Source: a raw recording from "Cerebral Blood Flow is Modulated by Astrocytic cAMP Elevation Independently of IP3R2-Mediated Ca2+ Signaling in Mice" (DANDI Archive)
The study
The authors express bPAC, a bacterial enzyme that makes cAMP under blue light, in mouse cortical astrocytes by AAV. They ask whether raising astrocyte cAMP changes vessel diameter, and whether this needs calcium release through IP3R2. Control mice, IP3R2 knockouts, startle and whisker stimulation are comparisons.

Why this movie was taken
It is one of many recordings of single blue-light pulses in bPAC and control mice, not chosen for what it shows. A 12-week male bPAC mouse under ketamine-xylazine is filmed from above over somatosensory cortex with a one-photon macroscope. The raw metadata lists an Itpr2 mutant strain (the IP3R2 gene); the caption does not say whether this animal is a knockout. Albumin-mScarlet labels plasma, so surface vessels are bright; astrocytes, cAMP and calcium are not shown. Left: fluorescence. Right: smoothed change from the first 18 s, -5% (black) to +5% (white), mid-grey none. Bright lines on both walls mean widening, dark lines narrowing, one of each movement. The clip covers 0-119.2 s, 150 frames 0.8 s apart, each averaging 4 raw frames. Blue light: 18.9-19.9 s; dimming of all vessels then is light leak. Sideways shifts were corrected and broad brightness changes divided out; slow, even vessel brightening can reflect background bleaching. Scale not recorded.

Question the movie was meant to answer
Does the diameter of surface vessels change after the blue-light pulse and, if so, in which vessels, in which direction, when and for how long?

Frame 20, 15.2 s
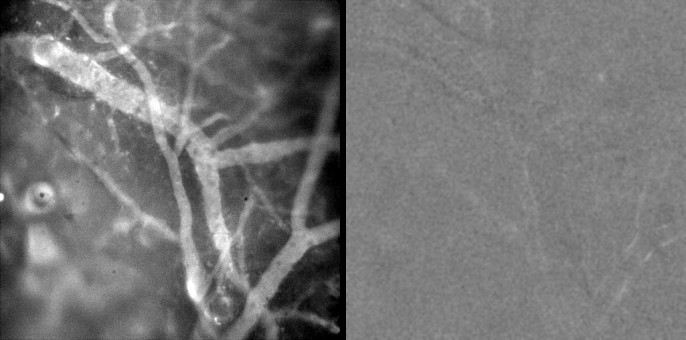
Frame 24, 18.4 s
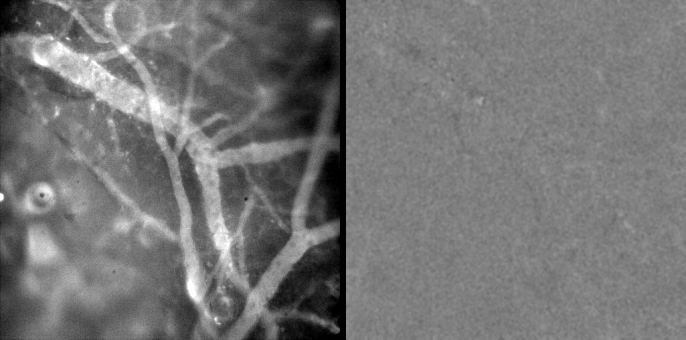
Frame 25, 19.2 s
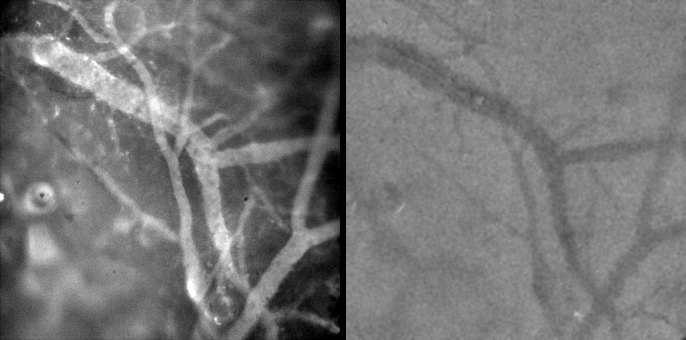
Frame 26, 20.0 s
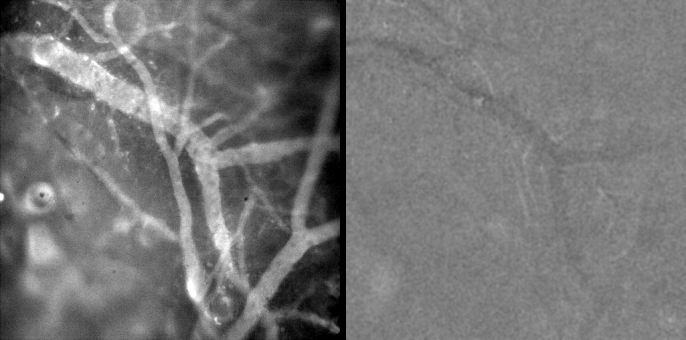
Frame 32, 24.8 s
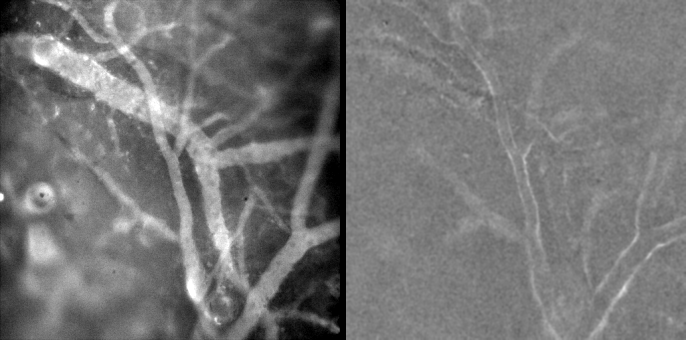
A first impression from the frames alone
A dim vessel fills with labelled plasma in repeated one-way bursts, before and after the pulse. Seen in frames: a bright line appears for one or two frames along the same course, its front advancing the same way each time (4.8, 8.8, 13.6 s before the pulse; 29.6, 33.6, 37.6, 40.8, 67.2-68.0, 72.0-72.8, 76.0-76.8 and 100.0-100.8 s, among others after it), then vanishes. A faint dark trace at 0.0 and 6.4 s fits an empty state lying below the baseline average. Established knowledge: pial vessels normally carry steady labelled plasma, so on/off filling is unusual. Inference: it may be a dural vein or lymphatic-like channel filled by breathing-related pressure, a vessel near its critical closing pressure, or red-cell-poor plasma plugs moving along a slow vessel. The background does not mention it, and its presence before the pulse argues against a bPAC response.

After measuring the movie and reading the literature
Brief bright pulses sweep along a dim vessel
In one recording, a dim vessel over a mouse's brain lit up 19 times in two minutes as short pulses of labelled plasma passed along it, three of them before the blue light; what drives them is unknown.

The first reader's observation holds for one vessel in one recording. In this ketamine-xylazine mouse a dim vessel crossing the upper field lights up 19 times in 119 s, each time for one to three frames, then returns to about its former level. The same measurement on six shifted courses finds no such frame. In the burst profiled in the fluorescence panel the lumen brightens as one central peak.

Direction is seen for some bursts only. In 5 of 19 the onset frame lights just the proximal end and the next reaches further; in 2 the tail has clearly left that end while the distal part is lit. The lag is positive in 14 of 19 and slightly negative in 5, all below one frame time.

Processing could not easily create this. Each frame averages four raw frames and the right panel is smoothed, shift-corrected and divided by broad brightness. These steps blur a fast bolus and hide its true speed, but do not draw a line along one curved course, which is also present in the fluorescence panel. Shift and sharpness do not change at bursts. Division could produce the broad dimming, and perhaps part of the patches that darken beside the course. The baseline includes three bursts, so the faint dark trace in empty frames is expected.

The bursts are not a response to the light: three precede it, the rate stays near 0.16 per second, and the 15 s gap spanning the pulse is within chance.

Cause is untested. Depth, vessel type, red cells, lymphatic markers, full-rate frames and breathing are not in the files. The most likely account is that red-cell-poor plasma passes intermittently through a superficial, perhaps dural, blood vessel. A control mouse shows bright and dark columns alternating in a superficial network, and another shows two longer fillings, but 0 of 5 other movies show the same short bursts. Uneven red-cell distribution at brain capillary junctions is known (PMC6750893).

A vessel near closing pressure and a contracting lymphatic stay open. Intervals, median 4.8 s, are more regular than a random train, though merging of close bursts favours that result. Arteriole dilation after bursts failed three tests. Unbleached plasma entering the lit field explains edge entry and fading, less well the rapid clearing.

The source paper was not available; the dataset record does not mention the bursts.

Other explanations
1. Collapsible vessel near its closing pressure, opened by sighs, venous pressure or vasomotion (about 20%). For: on/off filling. Against: no tie to motion. The event average shows pial arteriole dilation 1-2 frames later, but tests failed: split-half p=0.09, independent mask p=0.34-0.40, lag test p=0.08. Respiration and heartbeat not recorded, so not excluded.
2. Contracting lymphatic vessel carrying leaked labelled albumin (about 12%). For: intervals of mostly 3-9 s, forward transit in some bursts. Against: lymph should stay labelled between bursts; wall movement and markers untested.
3. Fresh unbleached plasma entering a slow vessel from outside the lit field (about 10%). For: signal enters at the edge and fades along the course. Against: it clears within 1-3 frames, and the tail moves forward in 2 of 19.
4. Light, reflection, registration or averaging artefact (about 2%). Against: visible in the fluorescence panel, fixed vessel-like path, no hits on shifted paths, no shift.
5. bPAC or blue-light response (about 1%). Against: three bursts before the pulse, unchanged rate.

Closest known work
Nearest opened: PMC6750893 (passages). Red cells distribute unevenly and alternately at brain capillary bifurcations, so outflow velocities in the two branches correlate negatively. Same kind of cause as proposed; it differs in being capillary, largely time-averaged, and without seconds-long plasma boluses. What is left as new: repeated short plasma bursts in one larger superficial vessel, described in one recording.
PMC10487464 (passages): same label, skull thinned until dural vessels are observable; arteriole diameter is the readout, and the passages returned describe no bursts.
PMC4181491 (opened): dural vessels in awake mice mostly constrict with running; diameter only.
PMC11931294 (passages): meningeal-vein haemoglobin falls at locomotion onset; no on/off transit in those passages.
PMC9606131 (passages): the albumin label; dura was removed in its craniotomy.
PMC4764666 (dural-vessel study by Gao and Drew): tried, not available.
Not opened: PMC12361817 (flow oscillations at 0.05-0.25 Hz in awake mouse brain); PMC12425481 (spontaneous contraction of collecting lymphatics).

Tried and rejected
- Coupling of bursts to arteriole dilation: seen in the event average, not significant in three tests.
- A pause caused by the blue light: the gap is within chance.
- Motion or focus as cause: no change at bursts. The lower field darkens very slightly (0.07 grey levels), too little and in the wrong direction to make a bright line.
- Simultaneous bright branch near (195-235,107): r no higher than 0.25 at any lag, not reliable.
- Physical speed: scale not recorded and fronts often cross much of the field within one 0.8 s frame, so not given.
- The upper vessel in rec_16130168 and a branch in rec_16130187 flicker weakly, without the one-sided burst shape (skew 0.37 and 0.0).
- rec_16130188: a thick, always visible vessel brightens and fluctuates after the first 18 s; not counted as a repeat.

